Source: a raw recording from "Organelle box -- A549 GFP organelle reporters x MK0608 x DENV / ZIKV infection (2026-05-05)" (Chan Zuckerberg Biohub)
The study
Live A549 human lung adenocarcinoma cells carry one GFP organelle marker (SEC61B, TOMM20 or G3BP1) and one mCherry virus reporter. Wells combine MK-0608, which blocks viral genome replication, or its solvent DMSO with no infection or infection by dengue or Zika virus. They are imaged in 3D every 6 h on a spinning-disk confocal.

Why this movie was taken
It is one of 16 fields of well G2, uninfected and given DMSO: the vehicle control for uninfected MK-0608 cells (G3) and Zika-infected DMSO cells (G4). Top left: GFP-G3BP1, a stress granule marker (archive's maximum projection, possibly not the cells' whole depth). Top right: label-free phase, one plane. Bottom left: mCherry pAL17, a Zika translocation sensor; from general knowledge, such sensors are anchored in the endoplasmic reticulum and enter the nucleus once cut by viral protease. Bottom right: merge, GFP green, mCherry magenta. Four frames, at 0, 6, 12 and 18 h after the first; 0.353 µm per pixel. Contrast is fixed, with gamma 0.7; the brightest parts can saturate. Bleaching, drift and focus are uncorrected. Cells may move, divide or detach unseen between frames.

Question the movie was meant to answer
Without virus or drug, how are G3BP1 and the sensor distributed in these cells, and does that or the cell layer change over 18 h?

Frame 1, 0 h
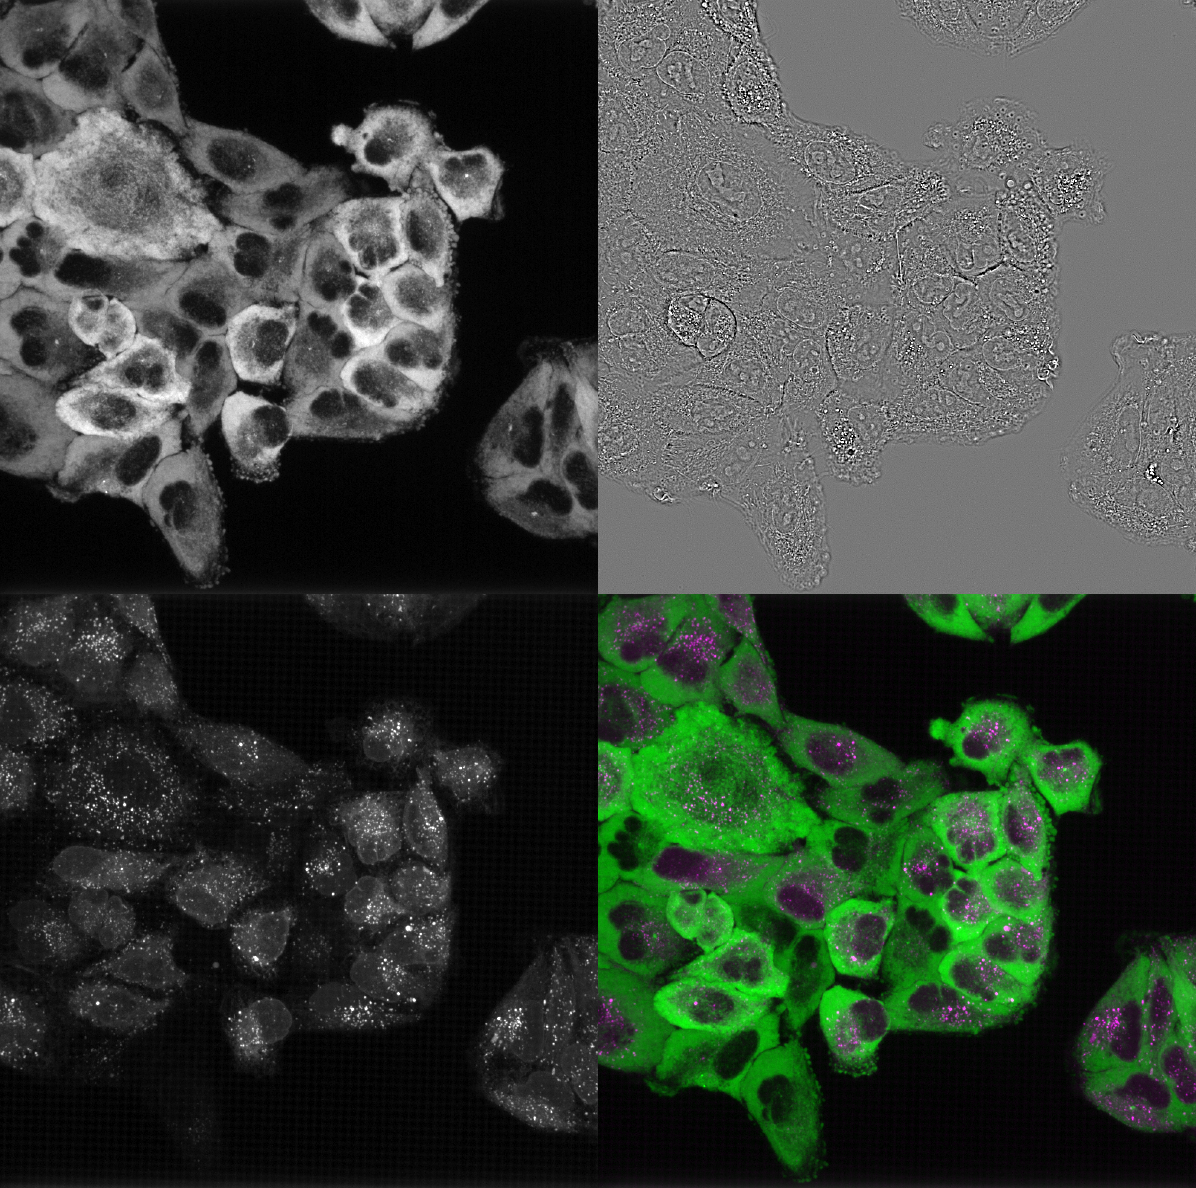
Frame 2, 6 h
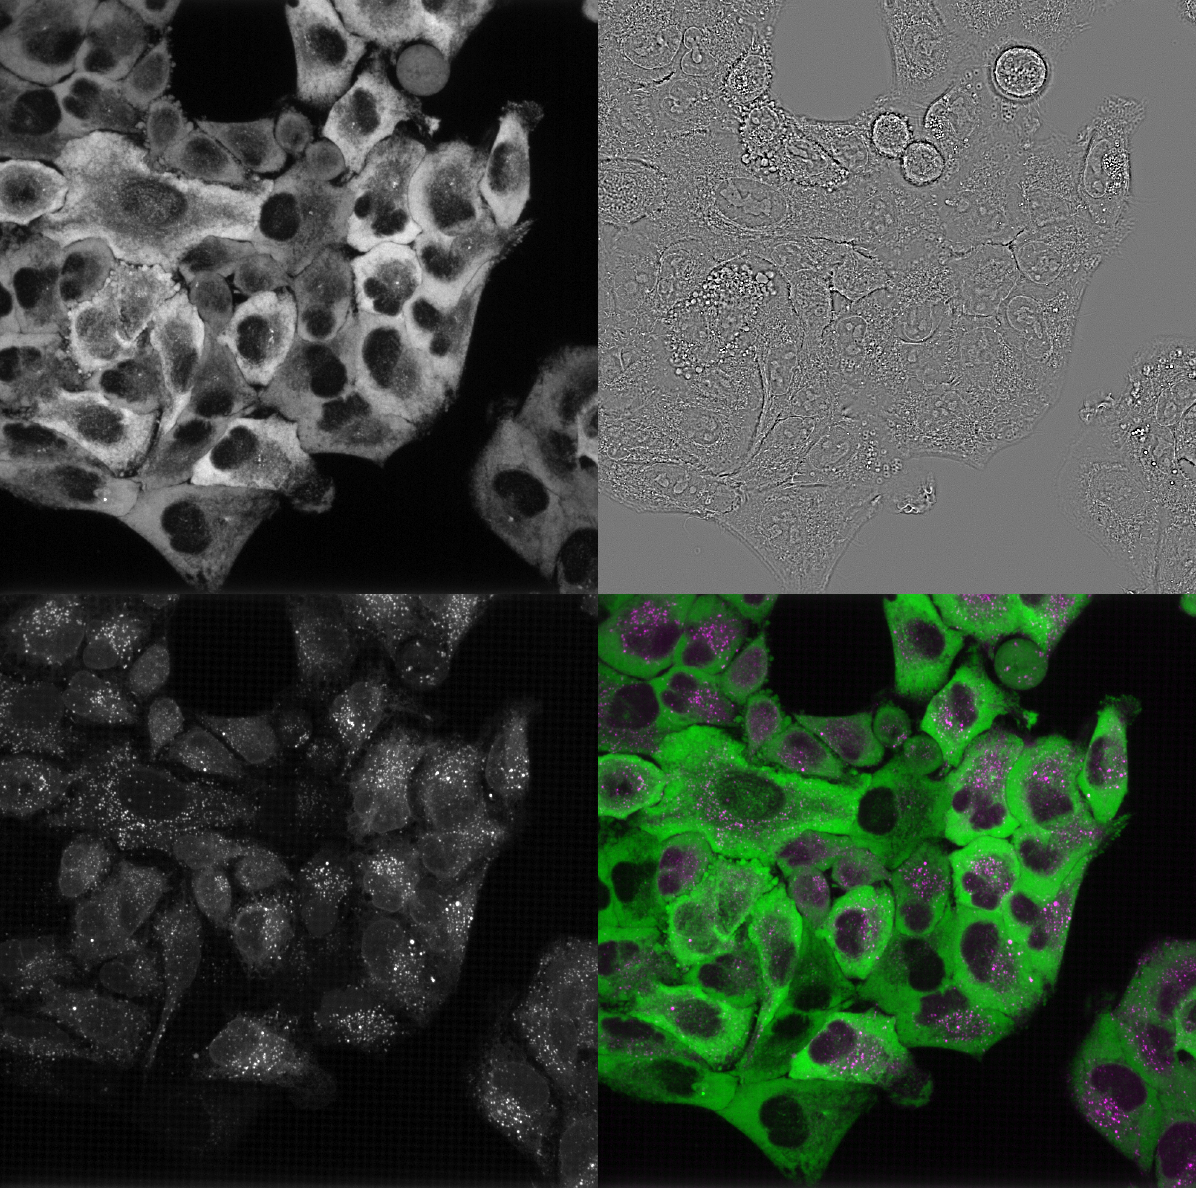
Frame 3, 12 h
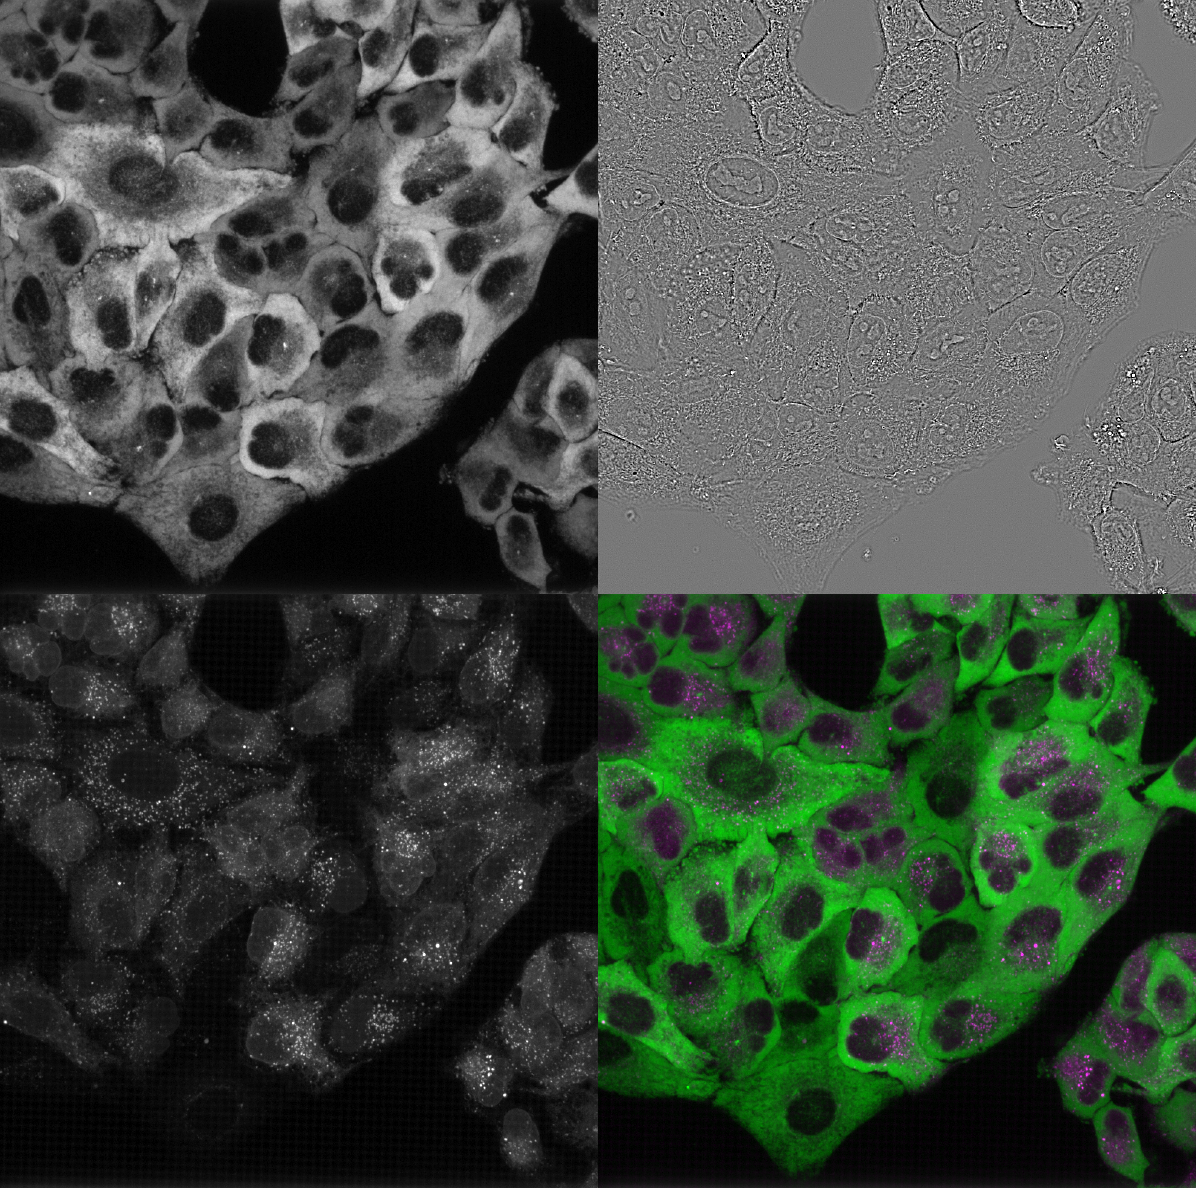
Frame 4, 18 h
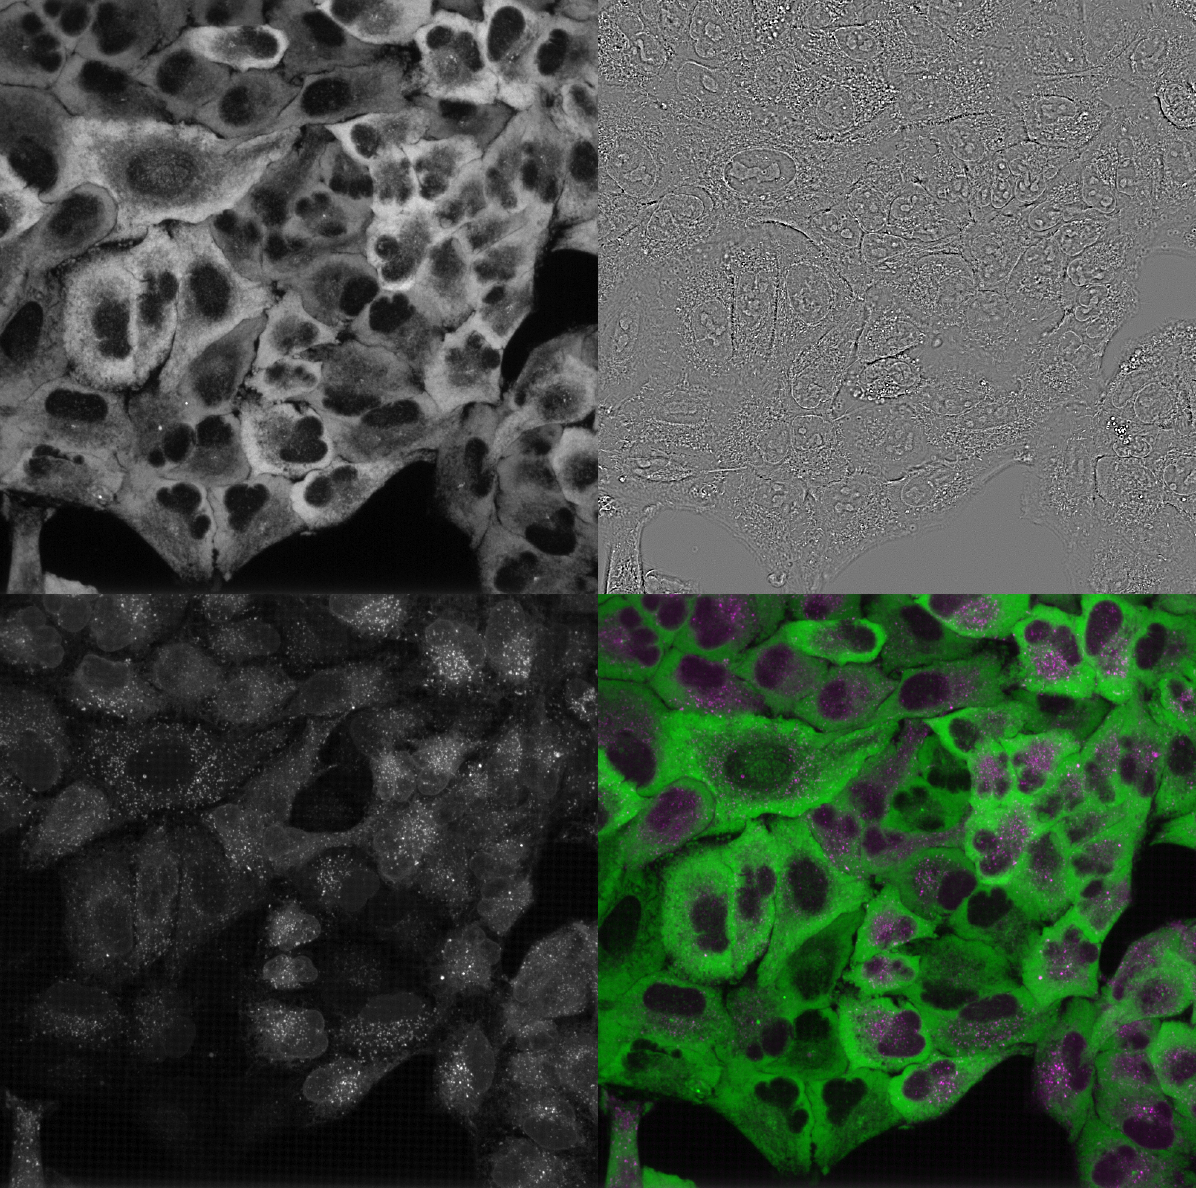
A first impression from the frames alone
Nuclei round up before division and are lobed again in the presumed daughters. In two lineages a lobed nucleus at 0 h becomes smooth and round by 12 h. It is then replaced at 18 h by two adjoining cells whose nuclei are notched, lobed or in pieces. This suggests that lobing is renewed at mitotic exit and relaxes during interphase, rather than being a fixed trait of some cells. Uneven envelope reassembly, chromosome missegregation or centrosomal pulling on a soft new envelope are possible causes; the frames do not separate them. Some cells keep lobed nuclei throughout, so the cycle is not universal. It matters for the assay because nuclear masks for the translocation ratio will fail most in recently divided cells.

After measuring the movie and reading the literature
Some lung-cancer nuclei look lobed after dividing
In uninfected lung cancer cells, 9 of 13 hand-picked presumed divisions ended with clearly more lobed daughter nuclei than the mother's, but of three cells actually caught rounded or in mitosis and followed, only one gave clearly lobed daughters.

First, what is missing. The claim needs time since anaphase, an unbiased choice of lineages and a DNA or lamin outline in 3D. None can be had from four frames 6 h apart. The nearest substitute, cells caught rounded or in mitosis, does not support it well: of three followed, one gives visibly multi-lobed daughters, whose outlines nevertheless score 0.91 and 0.89, one is followed by smooth nuclei, and one gives mostly smooth daughters.

The observation itself holds. In the lowest cell of the island a lobed nucleus becomes smooth, and by 18 h two cells with notched nuclei occupy its place: solidity 0.895, 0.959, 0.966, then 0.803 and 0.926. The sensor-poor cell does the same from a milder start, a notch at 0.948, and ends as two scalloped nuclei in the same sensor-free hole. Sisterhood is inferred.

In 13 presumed divisions from three uninfected fields, daughters were less solid than mothers in 11, by more than 0.05 in 9; nuclei that did not divide fell that much in 1 of 23 steps. These cases were hand-picked and unblinded, and five have poor outlines; among the other eight, seven fell. Adjoining lobed cells are easily accepted as sisters, so selection may inflate the result. Small undivided nuclei are often irregular too, so size or crowding may matter more than division.

Further counts against a simple cycle: three mothers were already lobed, one pair of new daughters was smooth, one cell was lobed in all four frames, some undivided nuclei became more lobed, and low-solidity objects did not become commoner in the main field by 18 h. Smoothing before division is seen in three lineages only.

Could the image make the lobes? The GFP is a maximum projection that may not span the cell, so overlying cytoplasm or Golgi can bite into a round nucleus. The mCherry rim and phase follow lobes in sensor-rich cells, but the sensor is too dim to check the two named lineages. Six-hour sampling hides division itself.

Mechanism is untested. Lobing after division is known with progerin (PMC13327547), after mitotic slippage (PMC13672370) and after YB-1 loss (PMC4350100). Untreated RPE-1 keep stable solidity through division; what remains new is a possible fall in untreated A549. No paper accompanies the record. That nuclear masks fail most in new daughters was not tested.

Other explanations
1. Size, crowding or cell height rather than division: small compact nuclei wrinkle and smooth as cells spread (PMC10308086). For: small undivided nuclei are also often of low solidity (c5 0.74 at 88 µm2, c6 0.82 at 116, c11 0.79 at 116); area and solidity correlate positively at p<0.05 in 9 of 24 frames (confounded by split lobes). Against: c10 is small and smooth (0.93 at 113); A and G daughters are large and lobed. About 50%; compatible with the main explanation; no area-matched test was made.
2. Selection: lobed adjoining pairs are easier to accept as sisters. Cannot be excluded; the mitosis-anchored cases point this way. About 35% that it makes most of the effect.
3. Projection: cytoplasm or Golgi over a round nucleus. About 15% as main cause. mCherry rim and phase follow the lobes in sensor-rich cells, not testable in the two named lineages.
4. Lineage errors: possible in single cases; less likely for A and B.
5. Missegregation or micronuclei: not testable without DNA.
6. Fixed trait of some cells: one bright cell is lobed at all 4 frames; A and L change, so not sufficient alone.

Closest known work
All read in passages, not in full.
PMC13672370 (opened), nearest: single-cell H2B imaging G2 to G1; solidity and circularity stay stable through ordinary division in diploid RPE-1 and fall after mitotic slippage, with microtubules forming invaginations. Left as new: a possible fall after ordinary division in untreated A549, in 9 of 13 presumed divisions.
PMC13327547 (opened): progerin-expressing cells become lobulated after division; fewer than 3% misshapen without it.
PMC4350100 (opened): YB-1 knockdown lobulates HeLa nuclei through faulty envelope reassembly at telophase; notes lobulated nuclei in cancer cells.
PMC13761373 (opened): blebs in mouse fibroblasts typically form within 12 h of mitosis; many need the next mitosis to be lost.
PMC10308086 (opened): excess lamina folds in rounded cells, smooth on spreading; says nuclei are rounded just after mitosis.
PMC6548778 (not opened, abstract): peroxide in mitosis alters nuclear shape.
No A549 report appeared in eight searches, which cover only open titles and abstracts.

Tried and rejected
Whole-field segmentation splits lobes into separate objects and picks up gaps, so it carries little weight; it showed no rise of low-solidity objects by 18 h. First hand-seeded outlines spilled into neighbours; a check replaced them and still has bad outlines. Rejected: that all daughters are lobed (H, M), and that nuclei always round up before division (C, I, J). Not run: area-matched comparison, blinded scoring, Zika fields, and the remaining G2/G3 fields.

